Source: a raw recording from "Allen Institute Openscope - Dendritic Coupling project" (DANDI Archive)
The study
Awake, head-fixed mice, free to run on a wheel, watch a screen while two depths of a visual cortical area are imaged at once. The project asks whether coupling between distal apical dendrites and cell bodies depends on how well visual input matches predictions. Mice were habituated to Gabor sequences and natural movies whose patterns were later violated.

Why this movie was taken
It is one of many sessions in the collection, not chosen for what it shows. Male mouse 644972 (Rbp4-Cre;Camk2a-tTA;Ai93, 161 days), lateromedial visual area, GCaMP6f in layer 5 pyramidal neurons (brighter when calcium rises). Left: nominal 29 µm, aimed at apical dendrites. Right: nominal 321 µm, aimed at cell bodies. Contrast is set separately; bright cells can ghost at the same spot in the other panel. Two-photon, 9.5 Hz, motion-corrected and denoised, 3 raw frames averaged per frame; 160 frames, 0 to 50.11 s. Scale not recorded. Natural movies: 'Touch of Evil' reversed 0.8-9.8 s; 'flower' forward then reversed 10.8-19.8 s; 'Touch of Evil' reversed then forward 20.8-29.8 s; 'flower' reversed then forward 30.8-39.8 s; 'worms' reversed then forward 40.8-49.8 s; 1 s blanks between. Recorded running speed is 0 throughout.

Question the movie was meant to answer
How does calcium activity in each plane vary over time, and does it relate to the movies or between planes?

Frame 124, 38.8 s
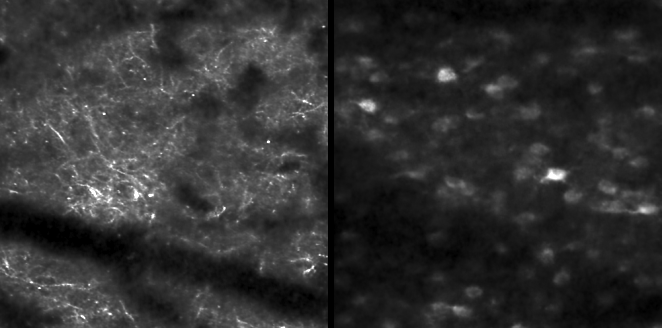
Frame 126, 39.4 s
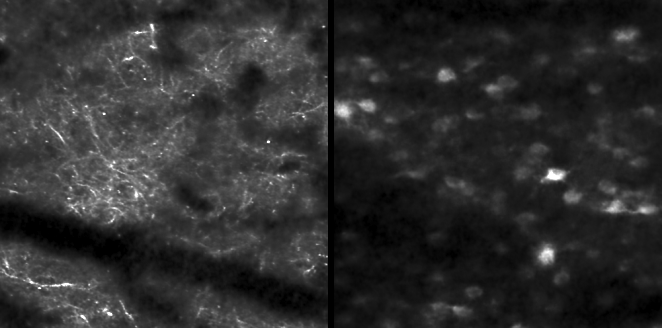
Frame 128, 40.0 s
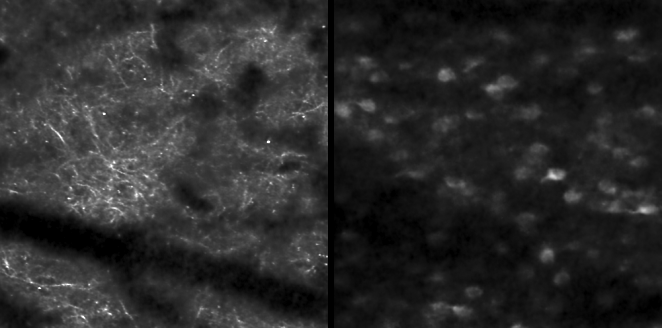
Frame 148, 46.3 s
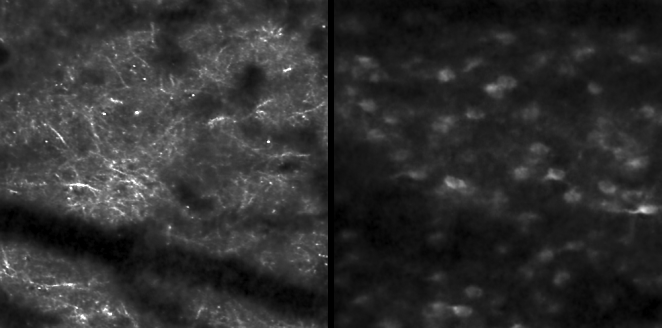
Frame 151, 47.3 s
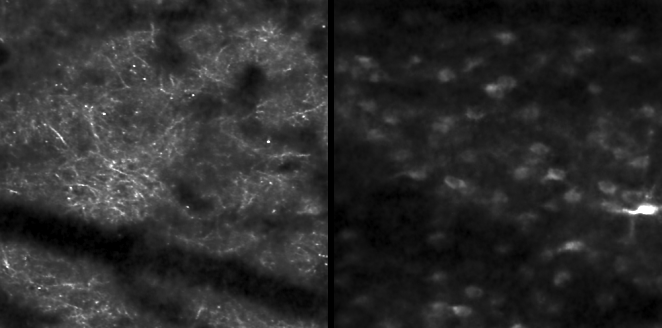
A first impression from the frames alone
One neuron's strong bursts may come with a tuft event at 38.8 s but not at 48.5 s. Frames: the central soma surges with filled processes at both times and is similarly bright, but the dense patch lights only at 38.8 s and has faded by 39.4 s while the soma is still bright. The notes took this as a sign that the patch is not its tuft. The shared offset seen in other pairs points to the patch as a candidate for its tuft. Inference: if so, coupling in this cell varies with context. The first burst falls in a group event with wide tuft activity and the second is largely isolated, as expected if tuft calcium needs coincident apical input. A focus change between the bursts, or a patch belonging to other cells, would give the same picture.

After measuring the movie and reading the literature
One neuron's burst with wide dendrite signal, one without
A deep cortical neuron fired two strong bursts; a patch of surface dendrites that may be partly its own lit widely with the first but at only two tiny spots with the second, a difference that unequal bursts or other cells' dendrites could explain.

The tests that would settle this (tracing the tuft, size-matched bursts over the whole session, unclipped raw data) cannot be run here. The next-day recording, which could be tested, went against a simple link between this soma and the patch.

In this one cell there are two bursts, and the superficial patch lights widely with one of the two. The cell surges at 38.8-39.7 s and 48.2-49.2 s. The image plane did not move. Two parts of the observation need correcting. The bursts start equal in unclipped pixels, but the first becomes 1.4-1.5 times larger. And the patch is not silent the second time: two small spots light, while the rest rises 3.8 units against 104, within noise.

The patch is also not one cell's. Pixels added at frame 125 follow another soma, at (212,254) (r 0.81). Those lit first, at frame 124, follow the central soma outside the first burst (r 0.53) better than either other candidate (0.04, 0.30). With the first burst left out, the best matches to its patch pattern are the two frames of the second burst, and this soma ranks first of 59. Dendrite onsets also lie to the left of soma onsets in 3 of 3 movies from this mouse.

Against this, nearly all the match rests on two spots. Without them the second burst ranks only 4th and 6th of 146 frames. One spot lights at frame 95 without this soma, and the other lies by a branch active when the soma barely changes. Soma (109,74) starts with the patch and never bursts again, so it cannot be excluded. In the next-day movie the same cell bursts, more weakly, without the pattern, though another pattern is recovered there. The previous-day movie could not be aligned.

My best reading is graded spread of somatic activity into a partly shared patch, with signals from other cells almost as likely. Graded spread is known: Francioni and colleagues saw about 40% of somatic transients fade before the tuft, depending on amplitude and distance, and distal signals needed firing above roughly 50 Hz. A modestly larger first burst near threshold would suffice, but that mechanism is untested here. Context dependence rests on one group burst and one nearly isolated burst, confounded with burst size.

Clipping and 0.3 s averaging cannot create the patch difference, but they hide true burst size and rate; denoising may hide weak dendritic signals. No publication was found for this dataset, and its record reports no such result.

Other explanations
(a) Most of the wide first-burst signal belongs to other cells, with at most the two spots from this soma: about 40%. Part is shown: the pixels added at frame 125 follow soma (212,254). For the early pixels, soma (109,74) also switches on at 124 and has no second event, so it cannot be excluded; unseen somata are likely too. Against: early pixels follow soma (220,175) better.
(b) Context-dependent coupling beyond burst size: about 10%. For: group v nearly isolated burst, equal onset amplitude. Against: 1 burst of each kind, the first 1.4-1.5 times larger at its peak, and parentage unproven.
(c) Focus or lateral movement: about 2%; stable structure.
(d) Soma (138,115), which also starts at 154 (onset 52), owns the spots: about 3%. It is silent at the first burst (7 and 2 units) and peaks at 156, after the spots.
(e) Crosstalk: excluded for the patch, which lies up to about 145 px from the soma; a faint ghost-like spot appears at the soma's own position in the left panel, and the onset cross-correlation has a zero-lag peak in the main movie.
(f) Clipping, 3-frame averaging, denoising: cannot create a 104 v 3.8 patch difference at one fixed contrast, since clipping reduces it. They do blur burst size: clipping hides the core peak, 0.3 s averaging hides burst rate, and denoising could suppress weak second-burst signals or sharpen them into spots. Raw frames are needed.

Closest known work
Nearest: PMC6974354 (Francioni 2019), passages opened. Same: awake mouse visual cortex, L5 soma and tuft calcium; about 40% of somatic transients attenuate before the tuft, by amplitude and distance; about 3% of tuft events are branch-specific; ex vivo distal signals need somatic firing above about 50 Hz; coupling at a given amplitude unchanged by visual stimulation or locomotion. Differs: V1, identified single neurons; here LM, dense labelling, inferred parentage. Left as new: only a hint, from 2 bursts, of comparing group and isolated bursts, which the passages read do not test.
PMC13537764, passages opened: frontal L5 tuft and soma; notes that hemi-trees can be highly independent (citing Otor 2022). PMC10192216, passages opened. PMC10860604 and PMC13050696 (variable backpropagation into tufts), abstracts only.

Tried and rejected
First offset analyses: left-shifted peak, but the main-movie maximum near zero with another normalisation; the zero-lag region was then masked. Patch-box correlation across sessions: dominated by diffuse changes and a neighbouring soma in rec_15984418. Whole-field hot-pixel enrichment: not specific, frames 37, 66 and 135 score similarly. Rec_15984418 frame 144: best match needs an edge-of-range shift of 12 px, rank 2, not counted; frame 117 ranks 28. The branch lit in rec_15984467 at 154 resembles main frames 28/148 and recurs at 44-46, where this soma shows no clear rise (0.7-5 units); it is probably another cell's, but no common soma was identified. Repeat-burst map comparison over 19 somata: map correlations mostly near zero in group activity; soma (212,254) repeats its dendrite pattern at 0.54-0.66 (positive control), while this soma's two bursts correlate at 0.21, which goes against simple faithful coupling.

